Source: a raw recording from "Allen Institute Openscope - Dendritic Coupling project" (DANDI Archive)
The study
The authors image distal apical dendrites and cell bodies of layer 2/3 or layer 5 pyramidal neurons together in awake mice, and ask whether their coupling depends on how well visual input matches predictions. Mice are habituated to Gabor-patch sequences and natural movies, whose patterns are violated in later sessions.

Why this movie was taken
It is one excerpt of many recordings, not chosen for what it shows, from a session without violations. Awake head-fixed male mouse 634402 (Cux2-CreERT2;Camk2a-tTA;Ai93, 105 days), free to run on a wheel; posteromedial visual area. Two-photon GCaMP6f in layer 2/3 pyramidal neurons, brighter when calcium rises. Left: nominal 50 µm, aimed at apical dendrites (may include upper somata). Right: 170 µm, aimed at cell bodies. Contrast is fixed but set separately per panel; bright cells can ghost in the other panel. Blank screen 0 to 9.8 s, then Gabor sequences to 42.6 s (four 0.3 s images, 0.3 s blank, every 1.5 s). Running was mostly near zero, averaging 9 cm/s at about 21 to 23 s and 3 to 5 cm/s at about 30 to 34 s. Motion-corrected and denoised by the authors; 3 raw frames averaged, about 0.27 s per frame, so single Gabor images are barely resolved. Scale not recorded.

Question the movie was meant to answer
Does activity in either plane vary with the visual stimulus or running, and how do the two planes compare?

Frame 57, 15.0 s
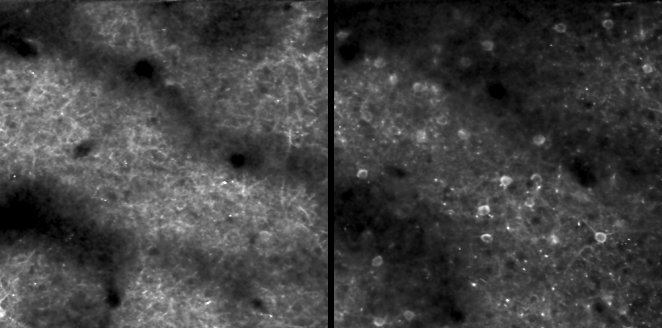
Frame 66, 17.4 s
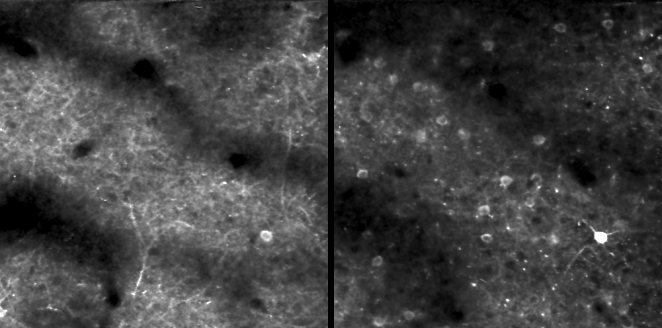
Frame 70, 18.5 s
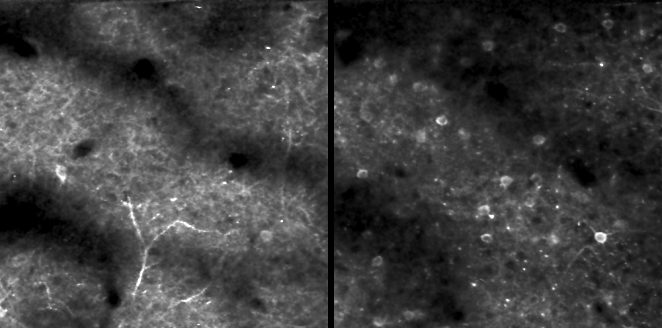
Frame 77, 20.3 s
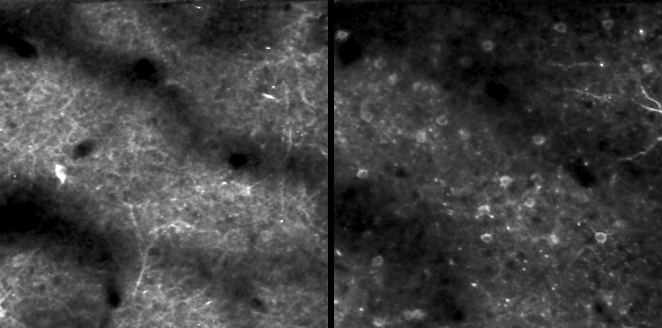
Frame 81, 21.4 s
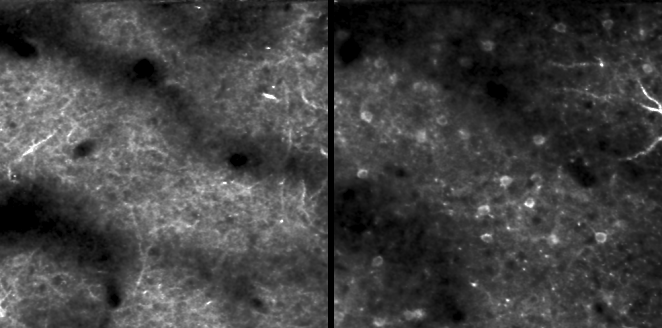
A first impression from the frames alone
Forked dendrite ramps for about three seconds, base of stem first, and takes about as long to empty. Seen: the lower stem is already faintly traceable at 15.0 to 15.8 s, clearer at 16.9 s, both arms follow at 17.4 s, everything is bright at 18.2 to 18.5 s, and the stem is still visible at 21.4 s. The visible onset is thus earlier than the steep rise from about 17 s. Known: GCaMP6f rises and decays much faster than this. Inference: a train of back-propagating spikes with rising rate would fit, as would repeated dendritic events or a plateau-like depolarisation entering from the stem. A long build-up in a whole branch with no identified soma is unusual among the brief events in this excerpt.

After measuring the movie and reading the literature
Dendrite's slow ramp is mostly two steps
One forked nerve-cell branch that seemed to brighten smoothly over three seconds gained most of its brightness in two quick steps about one second apart, while its faint earlier glow may be later signal leaked backwards in time by the noise-removal software, though it is larger than that leak usually is.

Two limits come first. This is one event in one dendrite, and the test that would decide the matter, undenoised traces, is not available. The artefact explanation of the early signal also fits less well than I first wrote.

A forked apical dendrite in area PM lights up once, reaching dF/F 0.28 over the fork against a noise sd of 0.006. By eye it fills slowly from 15 to 18.5 s. In the lower stem the filling is a staircase: a faint level from about 14.7 s, a dip in 20 of 24 pixels, a step at 17.1 s and another at 17.9 to 18.2 s. Upper stem and arms do not dip; they climb gently and then take the second step. The first step traces the whole fork but is relatively stronger low down: first-to-second ratio 1.01 in the lower stem against 0.33 to 0.42 elsewhere, or 0.84 against 0.34 to 0.48 in unclipped pixels. "Base first" is therefore better stated as "the first event was strongest low on the stem"; no travelling lag is resolved.

The faint early level may be partly software. Across 395 other sharp events, 303 rise 8 to 10 frames before their real step, against 207 in an earlier control window; counting each step frame once, 158 of 205 against 108. The lag is the same number of frames at 11.2 and 9.5 Hz, which points to the temporal denoiser; its identity is inferred from memory, not stated in the record. The dendrite's early level starts at this lag. Its size is the difficulty: relative to the first plateau, only 8 to 25 of 395 controls have as large a foot, depending on segment. Long-lasting controls do not have larger feet (1 of 22 reach 0.12 in each plane of this movie), and a linear leak predicts 5.2% in the lower stem where 8.2% is seen. I give 0.55 to leakage being most of the early signal and 0.3 to a real low-level rise beneath the steps.

The causes of the steps are untested: somatic bursts, local dendritic events and synaptic input all remain, because neither soma nor direction of travel is known. A weaker event that attenuates along a branch would be ordinary. PMC6974354 reports distance-dependent loss of small events in layer 5 tufts, and PMC8979587 reports branch-point attenuation in layer 2/3 slices. What would be new is a change in spread between two events a second apart in layer 2/3 in vivo, and one event cannot carry that.

The dendrite was not active in two further movies of the same field. Slow apparent rises occur in 5 of 6 movies, 67 of 200 peaks in this one, so the claimed unusualness is not supported.

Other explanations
(a) A genuine early low-level rise (rising-rate spiking or slow depolarisation) followed by the two steps: about 0.3. For: foot larger than in about 94-98% of controls relative to the first plateau; arms and upper stem climb without a dip. Against: onset at the leak lag; lower stem dips before step 1 in 20 of 24 pixels; much of the brightness comes in steps.
(b) One fast step at 18 s smeared backward: about 0.03. Two-step fits beat one-step in 4 of 4 segments (lower stem R2 0.955 vs 0.889; right arm only 0.973 vs 0.966), though more parameters always help, and the one-step leak weight of 0.65-0.70 is implausible.
(c) An overlapping process: about 0.3 for the extreme base (spots at 133,294 and 158,290), about 0.1 for step 1 of the lower stem, since step 1 traces the whole fork.
(d) Crosstalk from the deeper plane: about 0.02; that place stays within about 4.5% in the right panel during the event.
(e) Running: unlikely; mean speed near 0 until about 21 s. Visual locking cannot be tested with one event.
(f) Parent soma: right-panel cell at (107,121) correlates but lies about 175 px away with no link; not identified.

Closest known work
Nearest opened: PMC6974354 (Francioni 2019, passages). Awake mouse V1 layer 5: tuft events widespread and correlated; at least 40% of somatic events attenuate with distance toward the tuft, mostly small ones. Same: smaller event weighted to one end, larger event throughout. Differs: layer 5, many neurons, known soma and reconstruction; here layer 2/3, one event, direction of the soma unknown.
PMC8979587 (opened at passages): layer 2/3 slices, bAP calcium attenuates at branch points and fails in some branches. Same cell class; differs in known spikes and in being a slice.
PMC11630621 (not opened): layer 2/3 plateau potentials in rat slices, independent of the apical dendrite.
What is left as new: only that a pair of events 1 s apart differs in spread within one layer 2/3 branch in vivo, n = 1. No paper was found on the denoiser's foot; a failed search, not proof of absence.

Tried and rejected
Could processing have produced it? Denoising: could create the early foot (timing yes, size only in a minority of controls). Three-frame averaging: blurs each step by up to 0.27 s and can hide a base-to-arm lag. Clipping: affects 17-19% of stem-base and mid-stem pixels at peak and inflates step1/step2 there; unclipped pixels give mid stem 0.84, upper stem 0.46, arms 0.48 and 0.34, a smaller difference in the same direction. Excerpting: 42.6 s of a long session, so rarity and repeats are not testable. Motion rejected: 0.2 px or less. Expected larger feet for long-lasting events: not found, which counts against the leak account. Pre-step dip as a general leak signature: failed outside the lower stem. Parent soma by correlation: none connected. Same dendrite in two other movies: not active.

